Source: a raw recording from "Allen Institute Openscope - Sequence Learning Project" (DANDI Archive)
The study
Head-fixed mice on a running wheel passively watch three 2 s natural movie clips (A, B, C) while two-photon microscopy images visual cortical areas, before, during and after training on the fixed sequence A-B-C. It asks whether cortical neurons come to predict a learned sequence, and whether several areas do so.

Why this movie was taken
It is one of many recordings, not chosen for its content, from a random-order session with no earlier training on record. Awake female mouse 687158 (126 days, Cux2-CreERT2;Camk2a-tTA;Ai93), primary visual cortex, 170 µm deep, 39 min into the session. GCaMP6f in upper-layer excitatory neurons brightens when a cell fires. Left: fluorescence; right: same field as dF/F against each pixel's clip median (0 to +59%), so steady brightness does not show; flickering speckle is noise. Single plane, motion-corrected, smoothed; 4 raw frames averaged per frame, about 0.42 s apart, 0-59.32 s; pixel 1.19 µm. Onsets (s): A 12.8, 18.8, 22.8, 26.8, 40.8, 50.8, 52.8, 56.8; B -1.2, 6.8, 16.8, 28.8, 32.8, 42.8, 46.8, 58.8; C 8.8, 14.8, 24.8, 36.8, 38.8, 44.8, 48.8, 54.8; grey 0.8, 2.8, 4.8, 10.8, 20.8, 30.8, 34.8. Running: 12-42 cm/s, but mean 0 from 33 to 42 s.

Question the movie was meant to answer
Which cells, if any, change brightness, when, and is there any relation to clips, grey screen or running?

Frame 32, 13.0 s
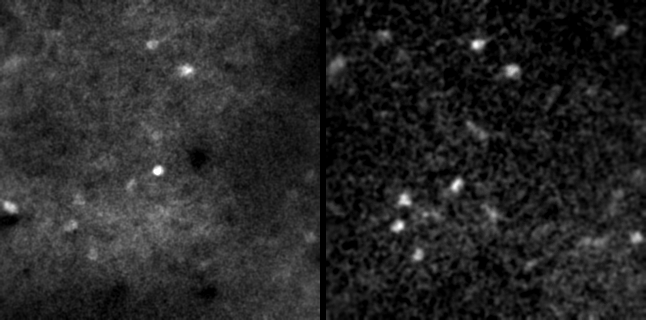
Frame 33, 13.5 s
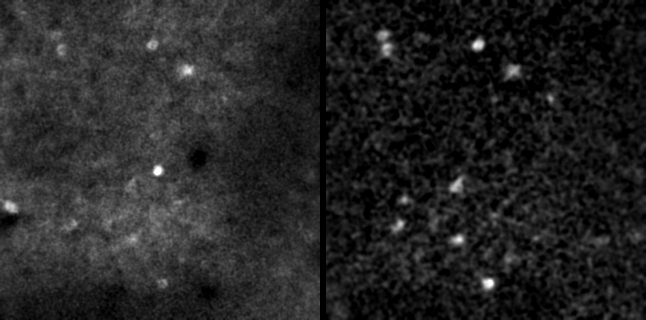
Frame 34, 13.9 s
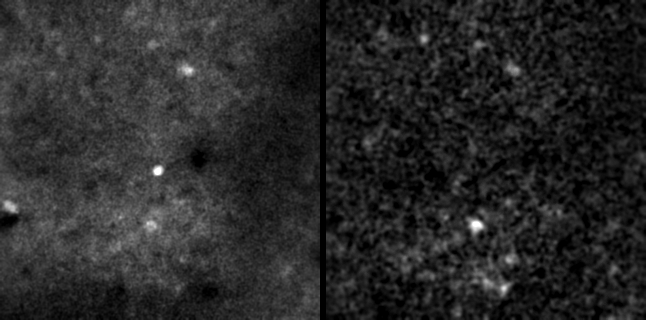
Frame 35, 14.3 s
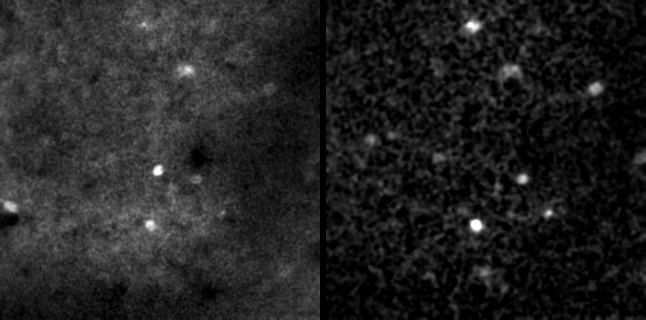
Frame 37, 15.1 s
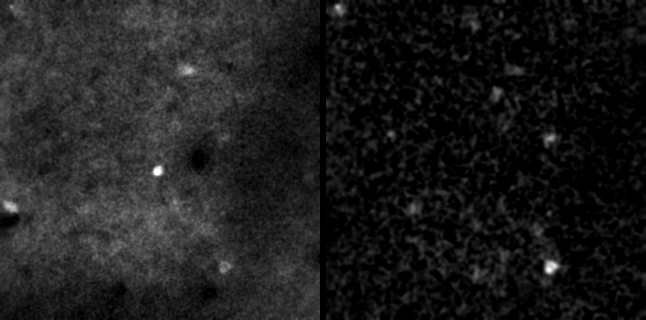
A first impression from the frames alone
The population surge repeats at the same delay with almost entirely different neurons. Seen: A after grey recruits about ten somata at 13.0 s and about eleven at 23.1 s. Only one faint upper cell clearly belongs to both, while the neuropil jump is similar. The stimulus, the preceding 2 s grey and running were nominally alike. A common drive with fixed tuning would be expected to recall more of the same cells. Inference: the field-wide input may be reliable while threshold crossing is set by each cell's moment-to-moment state, or the two events may have different causes. Two trials only.

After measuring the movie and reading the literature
Same clip, two bursts, mostly different brain cells
When the same film clip twice followed a grey screen, a mouse's visual cortex brightened about equally strongly both times, but only two of about 17 newly active cells were clearly the same; repeats of a clip usually share few cells in these recordings, so this is ordinary variability rather than a special turnover.

A mouse passively watching short film clips showed two conspicuous bursts in the upper layers of its visual cortex, both when clip A replaced a grey screen. The cause of their differing membership cannot be tested here: eye position, pupil, fine running and the rest of the session are not in the files.

The bursts are real. Frames 32 and 56 contain more active spots than any others (17 and 15), field fluorescence rises about 7-8% in the first frame after onset, and image motion is negligible. Most members are soma-sized and fade over following frames, as calcium transients do. Averaging could hide weak responses but could not make two sets of cells; the excerpt holds only two such trials.

The differing membership also holds: two of 18 and 17 newly active cells recur, with a borderline third. The reader counted one. A uniform pool predicts 1.6, but that yardstick is generous: different-clip onsets share almost nothing (75 of 77 pairs share no cell). So two shared cells are a little clip-specific recall, not its absence.

The trials were less alike than stated. Running averaged 29 and 14 cm/s. A had been shown shortly before the second burst but is not listed before the first. The first lasted about 1.7 s, the second one frame.

Nor is the turnover special. Across the full clip the pair correlates at 0.118, typical of same-clip pairs and above every different-clip pair. Of 38 same-clip onset pairs, 27 share no cell. In six of six movies, repeats of a clip share few cells, though more than different clips do.

Behavioural state, or gaze moving with it, is associated with which cells answer. Same-clip correlation is 0.26 between running trials but -0.03 between running and still trials, and a second session of the same mouse shows 0.16 and 0.02, with still trials agreeing among themselves at 0.18. That rests on one still stretch in each movie. It also does not explain this pair: both bursts fell in running periods, and the first most resembles a still trial. An apparent absence of clip A's usual cells did not survive unselected testing (2 and 0 of 11, 1.5 expected).

Sparse V1 populations whose members change from trial to trial are in print (PMC7018721), as are stochastic movie responses (PMC8397750) and dependence on behaviour (PMC9481246). The record does not report this pair. What remains new is only the example. The decisive test is the whole session: all A onsets after grey, deconvolved, with running and eye tracking if recorded.

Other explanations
1. Gaze shift, so that the same clip fell on other receptive fields: 0.35 as main source of the variability (overlaps with the best explanation). For: other A trials (26.8, 50.8, 52.8 s) agree with one another at 0.30-0.45 but not with the surges. Untested: no eye data.

2. Two different causes, with arousal, startle or re-running added in event 2: 0.2. For: one-frame decay, different coarse map, running dip. Against: both are locked to grey-to-A; the next largest grey-to-clip rise is 9.3 against 22.8 and 24.7 in the a check measure.

3. Stimulus-specific adaptation after A shown 4 s earlier: 0.15 as a contribution. For: histories differ. Against: back-to-back A at 50.8 and 52.8 s correlate 0.41.

4. Fixed tuning hidden by low sensitivity: 0.1. Against: a threshold of z>2.5 still recalls only 5 of 17 and 2 of 17. For: four-frame averaging can lose single-spike responses.

5. Neuropil, detection or display artefact: 0.05. Against: soma-sized spots, local background subtracted, decay over frames, stable image. For: a few members are small (2 of 17 and 3 of 17 below 40 um2), and a dark vessel rose 54 units with a 143 unit field rise in event 2 (3 with 126 in event 1), so some spread light is possible.

Processing: single-plane images, no projection. Averaging four frames blurs timing and hides weak events but cannot create two sets of somata. dF/F and display scaling were bypassed (left panel used). Excerpting matters: only two A-after-grey trials lie in this 59 s clip, so their membership is a small sample.

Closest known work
PMC7018721 (opened; Yoshida and Ohki 2020) is nearest. Same: mouse V1 two-photon; few cells per natural image, patterns change across trials (similarity to trial average 0.40), cells with overlapping filters active on different trials. Differs: static images, many repeats, awake data limited to still eyes, no surge after grey.

PMC8397750 (opened in passages; Xia 2021): repeated natural movies in mouse V1 with precise but stochastic episodes and high trial-to-trial variability. Differs: focus on weeks.

PMC9481246 (opened in passages): similarity of V1 responses to repeats of one movie depends on behavioural state. Same idea as the running/still contrast here; differs: Neuropixels.

Abstract only: PMC509408 (spike threshold amplifies input variability), PMC13738441 (fixational eye movements explain variability in marmoset V1), PMC12920600 (onset population bursts). PMC6948932 could not be opened.

Left as new: only this example, a pair of similar-sized onset surges with two shared cells. No new principle.

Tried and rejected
Motion and repeated frames: rejected. Overlap above a uniform pool: not found (P=0.48, 0.30), but that null is too generous; the same onset test finds P<0.05 in 3 of 38 same-clip pairs here and 6 of 30 in the second V1 session, 0 of 125 different-clip pairs, so it can detect recurrence. Coarse field maps matching: r=0.05. Absent 'usual A set': the nine-cell set (1 and 0 of 9 in the surges) was picked from four trials after looking and is not unusual: 26 of 70 quartets give a larger set, median 9; with six unselected trials the deficit is within base rate. Dropped as evidence. Pairs <5 s apart were included in a check and excluded in a check with the same result. Limits: ROIs found in the same clip, no deconvolution, sliding nulls not independent.

